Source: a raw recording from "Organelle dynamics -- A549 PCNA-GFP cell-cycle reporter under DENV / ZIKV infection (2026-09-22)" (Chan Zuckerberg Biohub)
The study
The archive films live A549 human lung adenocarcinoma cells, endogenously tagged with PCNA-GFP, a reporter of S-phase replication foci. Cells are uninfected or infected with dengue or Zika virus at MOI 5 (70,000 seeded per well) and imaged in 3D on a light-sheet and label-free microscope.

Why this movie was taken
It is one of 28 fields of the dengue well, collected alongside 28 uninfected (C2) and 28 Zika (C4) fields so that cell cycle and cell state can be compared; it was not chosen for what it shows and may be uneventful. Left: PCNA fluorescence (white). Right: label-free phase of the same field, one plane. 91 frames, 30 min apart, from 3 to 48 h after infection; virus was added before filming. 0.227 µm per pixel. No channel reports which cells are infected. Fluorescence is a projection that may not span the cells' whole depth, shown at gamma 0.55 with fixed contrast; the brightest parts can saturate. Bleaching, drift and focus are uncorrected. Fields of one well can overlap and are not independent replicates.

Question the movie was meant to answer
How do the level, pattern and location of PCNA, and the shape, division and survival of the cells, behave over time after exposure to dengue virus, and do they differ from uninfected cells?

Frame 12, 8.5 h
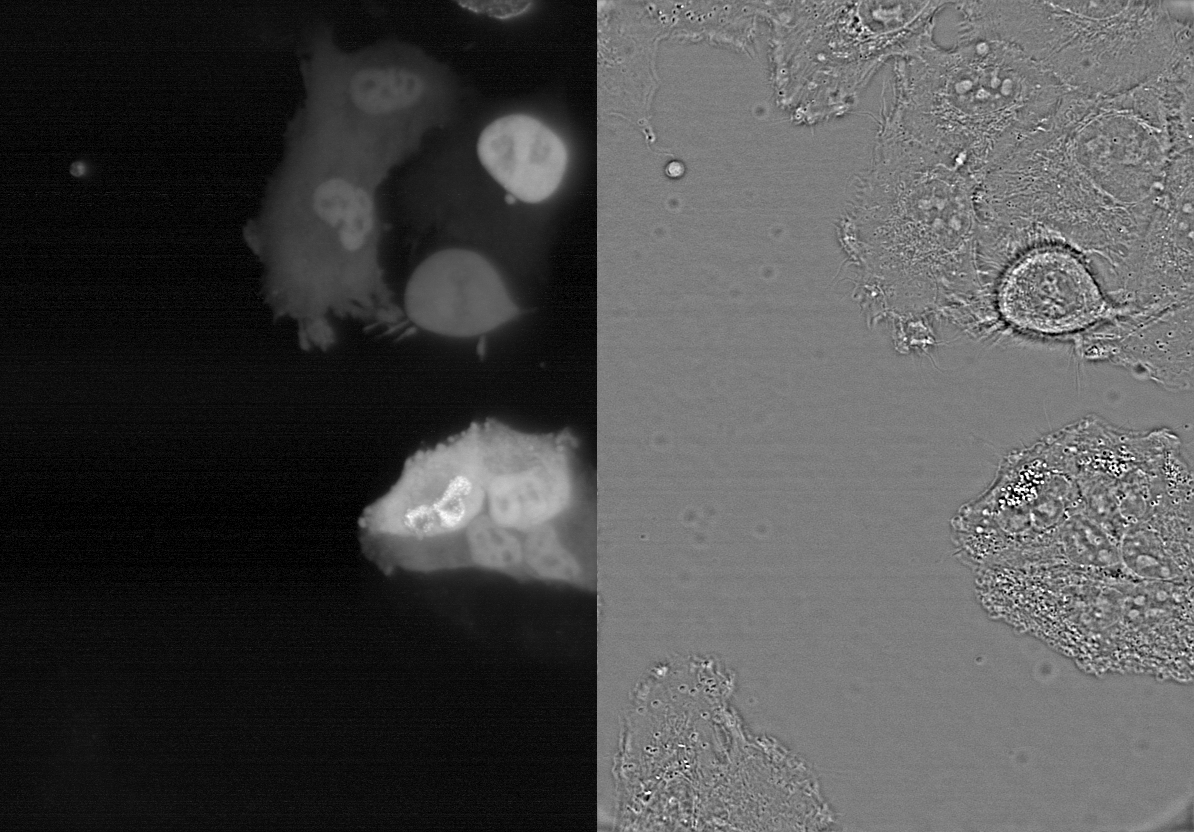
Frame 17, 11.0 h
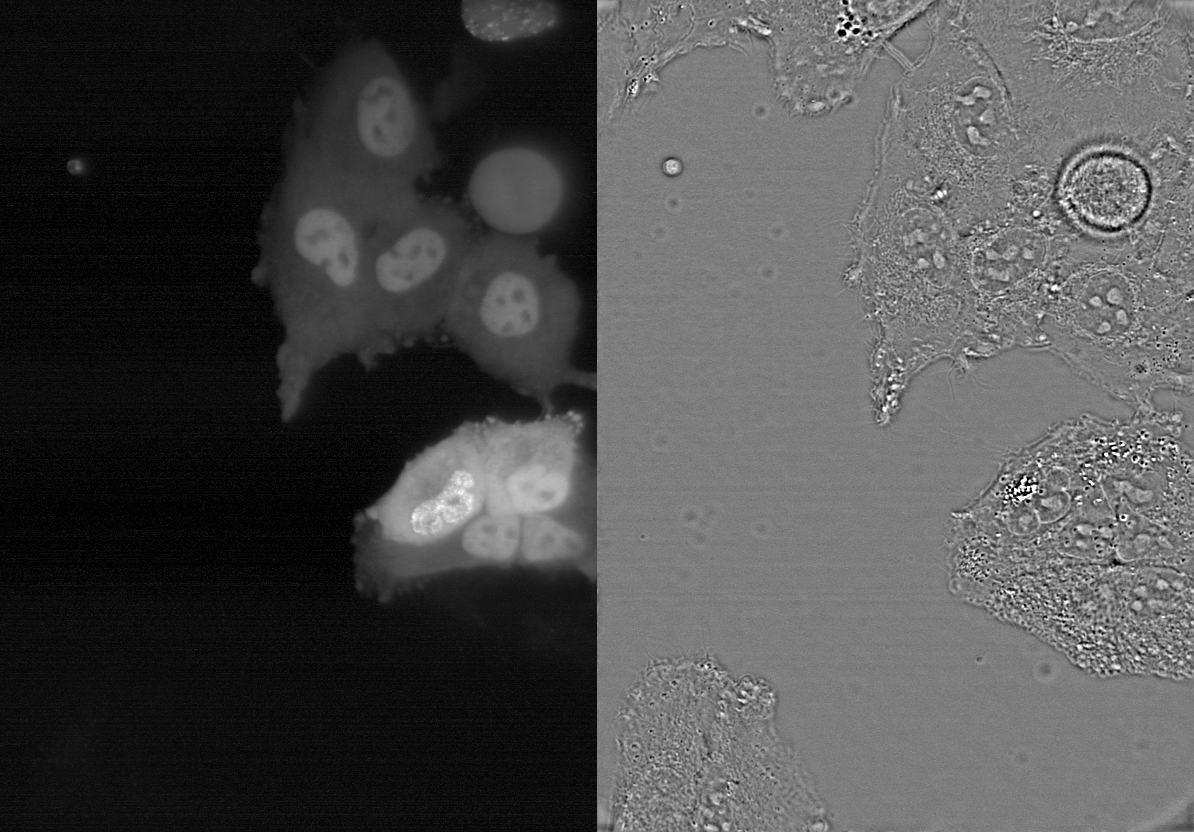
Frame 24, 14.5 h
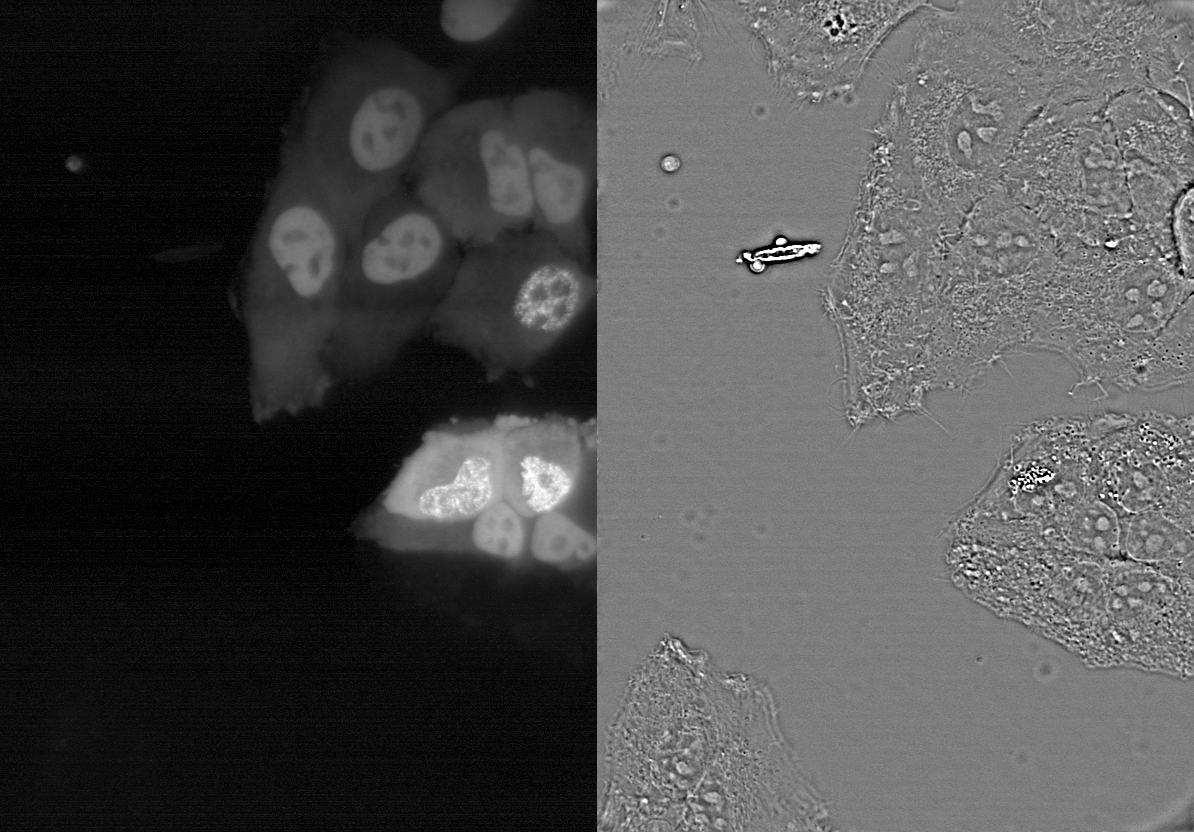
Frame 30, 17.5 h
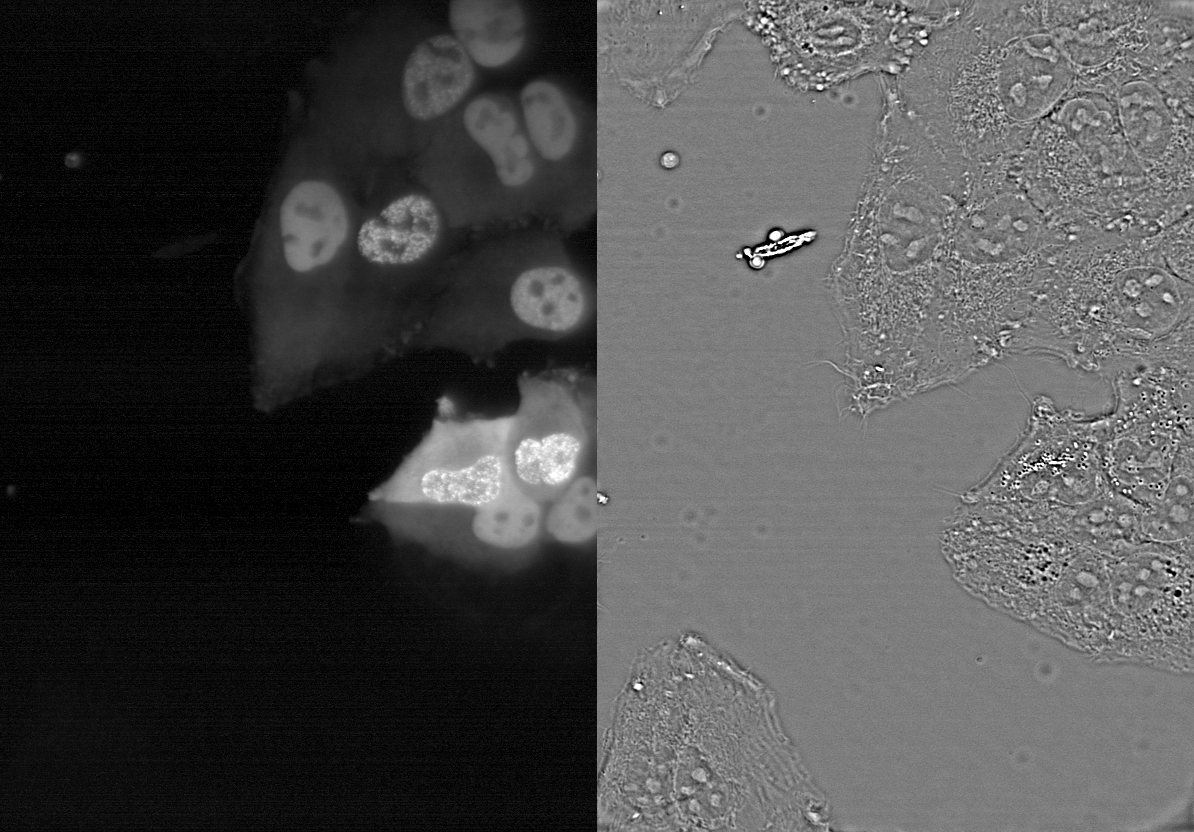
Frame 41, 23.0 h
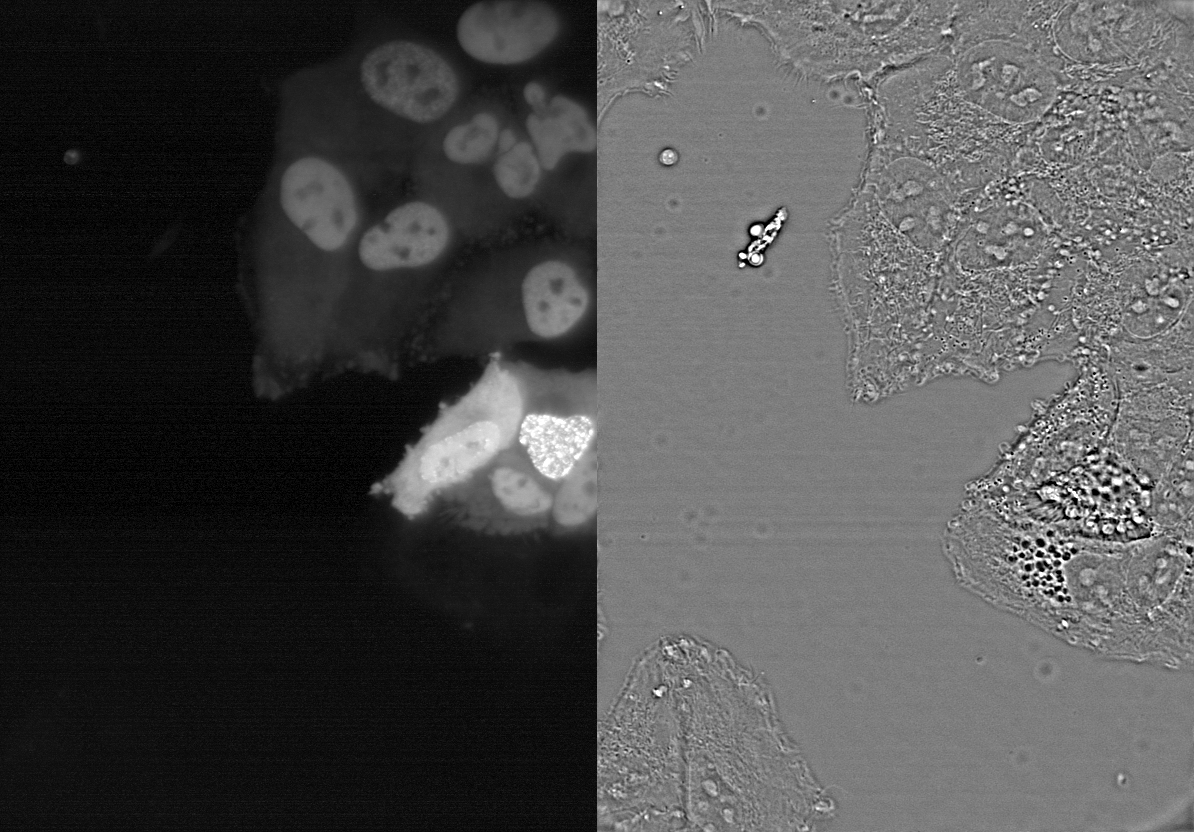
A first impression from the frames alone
Replication foci fade at nearly the same clock time in cells that entered S phase hours apart. Seen: the right-hand daughter gains foci at about 13 h, the central one at 16 h and the upper one by 16.5 h, yet all three lose most foci contrast between about 17 and 19.5 h. None shows late-S clumps or mitosis before death. The loss follows clock time rather than time spent in S, so an S-phase programme explains it poorly. Both cytoplasm-bright cells keep strong foci through the same window, which weakens a whole-field focus or bleaching explanation. Inference: a shared trigger (an infection stage, nucleotide shortage, a stress checkpoint) may stop fork activity or shrink foci below resolution about 4-12 h before death. The right-hand nucleus looks slightly more textured again at 18 h, so the fade may not be smooth.

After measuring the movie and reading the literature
DNA-copying spots vanish early in dengue-exposed cells
In one dengue-exposed well, 12 of 12 cells followed from the start of DNA copying lost the glowing spots of the copying machinery or had them sharply dimmed, usually early and sometimes only for a few hours, while none of 11 uninfected cells lost them partway; whether the virus is the cause was not tested.

Untested first: no channel marks infection, DNA synthesis was not measured, and there is one well per condition. Virus as cause and stalled forks as mechanism are therefore inferences.

A cell copying its DNA shows PCNA as bright replication foci. The first reader saw three daughter nuclei lose them together although they had entered S phase hours apart. The pixels confirm the loss in 3 of 3: contrast rose at 13.5, 16.0 and 16.5 h and fell at 17.0, 18.0 and 17.5 h to near the non-replicating level. PCNA stayed in the nucleus and nothing was saturated.

Could the projection have made this? Blurring a nucleus with foci can imitate the drop, so sharp nucleoli are weak evidence, and rim sharpness fell with the foci in three other nuclei. The better evidence is neighbours: in field 0165 one nucleus is smooth while the next has strong foci, and three hours later they swap. Raw stacks would settle it for single nuclei.

Uninfected cells give the reference. Foci are bright at onset, become finer, then form large late clumps and vanish within a frame or two. Four complete S phases lasted 14-18 h, and 0 of 11 nuclei became smooth midway. One control dipped from 0.143 to 0.060 in early S, so the first part of the fade is ordinary.

In the dengue well, 12 of 12 nuclei with a usable onset lost or strongly dimmed foci, 1-14.5 h after S entry, in all four fields; 9 of 9 entering from 11.5 h on did so within 12 h. Cells were chosen by eye and are related. Cells already in S at the start of filming in the main field and 0090 finished and divided.

Two parts of the first reading change. The common clock is not upheld: collapses run from 15 to 24 h, the three-nucleus coincidence is not significant (1 of 6 permutations), the 'unaffected' bright cells fade later, and among late entrants clock and S-age cannot be separated. And loss is not always terminal: foci clearly returned in 4 of 12 and partly in 3. One returning nucleus had only dimmed and went on to late S; another died within an hour or so.

The nearest opened work is hydroxyurea-induced stalling, where PCNA foci dissolve and washout restores them (PMC11765805). Dengue's repression of host translation, shown in A549 (PMC5225315), is one possible cause; nucleotide shortage, checkpoint signalling or approaching death are others. The record has no paper. What remains new is early, sometimes reversible loss of PCNA foci in a dengue-exposed well. EdU pulses with NS3 staining in replicate wells would decide.

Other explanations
1. Ordinary early-S dimming with foci below resolution. FOR: control 'tl' falls from 0.143 to 0.060 within 3.5 h, so part of the fade is normal; U keeps texture. AGAINST: 0 of 11 controls reach the smooth level; R and C stay there about 10 h. About 12%.
2. Focus, projection or bleaching. FOR: blur alone can imitate the contrast drop and leave nucleolar edges; rim sharpness fell during loss in bright right (0.270 to 0.150), n2 (0.220 to 0.141) and n1 (0.213 to 0.155), though foci at the rim contribute to that measure; in 0008 'a' it rose with returning foci (0.130 to 0.189). AGAINST: neighbours in the same frames behave oppositely; rim is nearly unchanged across the fade in C (0.150 to 0.145-0.149); post-fade edges match pre-S. A single nucleus moving in z is not excluded without stacks. About 8%.
3. Short but complete S phase. AGAINST: no late-S clumps in 5 nuclei, foci return in 4, no mitosis seen in R, C, U. About 3%.
4. Failing metabolism before death. FOR: 0008 b and c and bright right flicker in their last hours. AGAINST: R, C survive about 10 h and p, q beyond 15 h after loss. This could be the mechanism in some cells.
5. A well effect other than virus (medium, handling): not testable with one well per condition; about 20% as the cause.
6. Shared clock trigger at 17-19 h: against, losses also at 15-16 and 20.5-24 h; a local trigger in one cluster remains possible, about 15%.

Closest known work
Nearest opened: PMC11765805 (targeted passages). Hydroxyurea dissolves PCNA foci in live cells within minutes, released PCNA joins the free pool, the largest foci keep a residue, and washout restores foci. Same: reversible loss with PCNA retained; large residual foci (0165 n1). Differs: drug, not virus; minutes, not hours. Left as new: spontaneous early loss, in some nuclei reversed, in a dengue-exposed well.
PMC5225315 (opened, targeted passages): dengue represses host translation in Huh7 and A549; the passages read do not address DNA replication or PCNA. Possible cause only.
PMC3447815 (not opened; abstract): normal early, mid and late S patterns from live endogenous PCNA.
PMC5464964 (not opened; abstract): endogenous tagged PCNA as a cell-cycle reporter.
PMC9749466 (not opened; abstract): chikungunya activates Chk1/Chk2; no live foci in the abstract.
PMC9606669 (not opened; abstract): Zika and DNA breaks/DNA-PKcs; no live foci in the abstract.
Ten searches of open papers do not prove absence.

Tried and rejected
- Universal clock: not upheld.
- Bright cells as no-fade control: rejected, they fade later.
- First metric without nucleolar mask: floor raised to 0.07-0.08, apparently by nucleolar edges; replaced.
- Nucleolar edges as proof of focus: downgraded after the blur simulation.
- Automated collapse calls: wrongly flagged early-S dips in control 'tl' and main bright right and missed partly tracked nuclei; corrected against images.
- Broken or incomplete tracks (bright left, 0008 'e', control br, br2, pair): not used quantitatively; bright left is by eye.
- 0008 'd' drops from 0.071 to 0.026 at 22 h, but its onset is uncertain: left out of the 12.

